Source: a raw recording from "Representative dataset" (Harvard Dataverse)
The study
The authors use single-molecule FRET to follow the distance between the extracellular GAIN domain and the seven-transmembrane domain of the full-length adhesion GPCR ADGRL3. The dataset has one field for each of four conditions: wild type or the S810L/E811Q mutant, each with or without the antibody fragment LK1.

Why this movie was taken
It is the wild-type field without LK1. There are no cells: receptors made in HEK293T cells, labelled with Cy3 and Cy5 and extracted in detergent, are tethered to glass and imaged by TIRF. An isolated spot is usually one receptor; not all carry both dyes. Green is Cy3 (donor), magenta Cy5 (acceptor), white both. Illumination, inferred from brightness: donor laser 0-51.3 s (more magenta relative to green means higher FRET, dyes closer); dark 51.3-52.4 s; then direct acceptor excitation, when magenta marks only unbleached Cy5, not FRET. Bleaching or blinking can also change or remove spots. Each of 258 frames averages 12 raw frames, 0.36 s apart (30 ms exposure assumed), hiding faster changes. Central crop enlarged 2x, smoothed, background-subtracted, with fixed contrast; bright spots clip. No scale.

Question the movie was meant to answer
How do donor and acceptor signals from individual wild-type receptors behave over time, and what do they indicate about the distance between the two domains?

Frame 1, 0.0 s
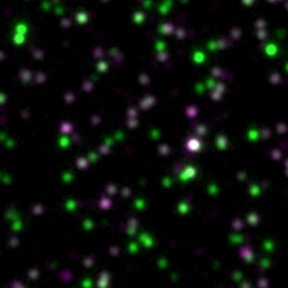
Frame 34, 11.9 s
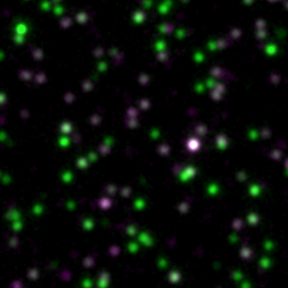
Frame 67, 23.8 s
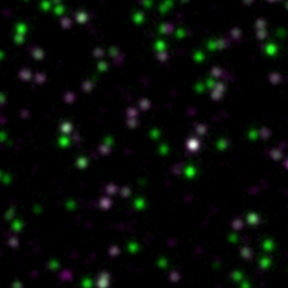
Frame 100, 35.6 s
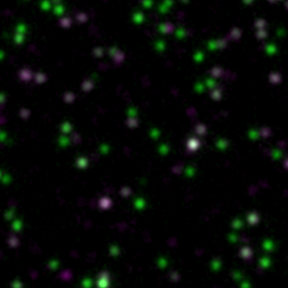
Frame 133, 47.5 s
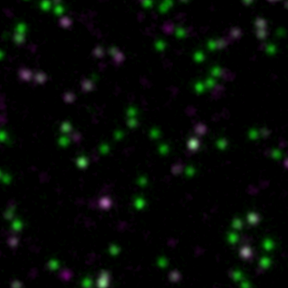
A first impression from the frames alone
One receptor makes brief, reversible, opposite Cy5/Cy3 excursions to a higher-transfer level. Seen: near 10.4, 13.9 and 17.6 s, and more weakly near 23.4 s, Cy5 rises while Cy3 falls for up to about 1 s. In the strong later cases the Cy5 share goes from about 0.6 to 0.85, then returns. Under direct excitation the Cy5 later disappears in one step by 68.4 s, which fits a single acceptor and argues against two acceptors blinking. Known: opposite donor and acceptor changes that conserve signal are the signature of changed energy transfer. Inference: brief approach of the GAIN and transmembrane domains. Dye reorientation or a changed local dye environment could look the same.

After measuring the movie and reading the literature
One receptor briefly jumps to higher energy transfer
One tethered receptor switched three times, for about a second or less each, to a state where its two dyes exchanged more energy, but its displayed total brightness rose each time, so the movie cannot tell moving receptor parts from a change in the dyes.

The decisive tests cannot be run: there are no 30 ms traces, polarisation, lifetimes, dye swap or rigid control. Signal conservation could be tested and came out against the simplest distance reading.

What is seen: one isolated wild-type receptor, among 44 usable dual-labelled spots, makes three strong excursions near 10.4, 14.0 and 17.6 s and one weak episode at 23-25 s. The Cy5 share goes from about 0.6 to 0.85-0.89 and returns within about a second; Cy5 nearly doubles while Cy3 about halves. None of 129 time shifts reproduced the number of opposite runs. The spot is unclipped, stationary and its neighbours do not change with it. Cy5 later vanishes once at about 68 s, which fits one acceptor then, but not necessarily 45 s earlier.

The first reader assumed conserved signal. Instead the total dims by 20% at about 9 s with the share unchanged, and rises 25-35% in each strong excursion, to near its initial value. Cy5 gains 2.2-2.7 times what Cy3 loses, against 0.55-1.26 in eight WT acceptor losses.

Several results weaken this objection. Four of 43 acceptor-loss steps across the dataset are as extreme. In four of four other molecules with both kinds of event, excursions also exceeded the molecule's own acceptor-loss ratio, so the mismatch is not special to this spot and may partly be bias. The ratio depends on how the display is linearised. Only three of four episodes lie in the dim spell.

Inference: energy transfer probably rose. A dye-environment or orientation change is slightly favoured (0.45) over approach of the GAIN and transmembrane domains (0.38). Cy3 brightness switching from hindered photoisomerisation is known in DNA.

Repetition: strict upward excursions occur in 6 of 173 spots: WT 3/44, mutant 1/57, mutant+LK1 2/39, WT+LK1 0/33. Repeated jumps to about 0.86 occur in this spot alone. A mutant spot rising from 0.17 to 0.40 with total x1.07 is a cleaner candidate for motion. No condition effect can be claimed.

Averaging may blunt levels and hide fast blinking, but does not create opposite jumps.

The source could not be opened; a citing paper credits it with three slowly exchanging GAIN states. The nearest paper opened, on the glucagon receptor, shows similar switching but required stable totals. This is a real, ordinary kind of single-molecule switching whose cause remains unresolved.

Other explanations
1. Brief approach of GAIN and transmembrane domains, about 0.38. FOR: anticorrelation, similar level on 3 of 3 visits, single acceptor at the end; three slowly exchanging GAIN states reported for this receptor (second-hand); detection-ratio argument not decisive (above). AGAINST: total not conserved in 3 of 3 strong excursions; no rigid control. Share 0.60 to 0.86 read as efficiency would be about 0.94 to 0.74 R0, uncorrected and not a measured distance.

2. Second, mostly dark acceptor that bleached before direct excitation, about 0.10. FOR: would raise transfer and Cy5; direct excitation starts 27 s after the last episode, so the single loss step cannot exclude it. AGAINST: it must be dark nearly always; final Cy5 level (0.25) is at the field's lower quartile, which speaks only about the acceptor then present.

3. Overlapping molecule or passing fluorophore, about 0.04. AGAINST: Cy3 falls with each Cy5 rise; centroid fixed.

4. Noise, focus, laser, drift, clipping or repeated frames, about 0.03. AGAINST: per-spot null, local effect, no clipping or frame jump.

5. Blinking of the only acceptor cannot cause upward jumps from a stable intermediate share; with sub-frame blinking at baseline, a fast-blinking acceptor resting in its bright form could. That would be a dye effect under the leading explanation, and needs the 30 ms data.

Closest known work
Nearest paper opened: PMC10514447 (keyword passages). Glucagon receptor smFRET between extracellular domain and 7TM shows abrupt two-state switching (near 0.75 and 0.91) with anticorrelated dyes. SAME: assay and kind of switching. DIFFERS: non-adhesion class B receptor; it selected traces with stable total intensity, which this spot fails. LEFT AS NEW: only one ADGRL3 molecule doing this, with a total that changes.

PMC6265455 (opened, keyword passages): Cy3 on DNA switches brightness up to about 2.5-fold through restricted photoisomerisation, without acceptor. A possible dye mechanism; different system.

PMC12488864 (opened, keyword passages): cites the source's three slow states; no new FRET.

PMC11615224 (source; not openable): see above.

PMC11065046 (search result only): dye orientation dynamics alter the Foerster radius.

PMC12394075 (opened, keyword passages): mGluR2 smFRET with unnatural amino acids; passages seen do not show this.

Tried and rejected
- Averaging: each frame is a 12-frame mean. Averaging shortens or blunts visits and can blend states, so true levels and dwell times are unknown; it cannot by itself create opposite jumps above the surrounding level. It can hide fast blinking behind the 0.6 baseline.
- Projection: single TIRF plane, none. Excerpting: the crop hides nothing relevant; the donor period ends by illumination, not by bleaching, so late exchange is unseen.
- Display processing: smoothing, per-frame background subtraction and gamma could alter totals. Ratio at r=1-5 px is 2.2-2.5, 2.9 at r=9 where 41% of Cy3 pixels are zero; linearisation matters as stated.
- Field-wide change at 9 s: rejected.
- My first loose count (WT 5/44, WT+LK1 3/33, mutant 5/57, mutant+LK1 3/39) included bleach edges; replaced by the strict count.
- My first statement that all episodes lay within the dim spell was too strong: 3 of 4.
- The p=5e-6 for the total used hand-picked frames that are not independent; not relied upon.
- Total steps at constant share elsewhere: WT 4/41, WT+LK1 5/31, mutant 7/54, mutant+LK1 3/37, by threshold.
- HMM not fitted: three short visits cannot constrain rates.

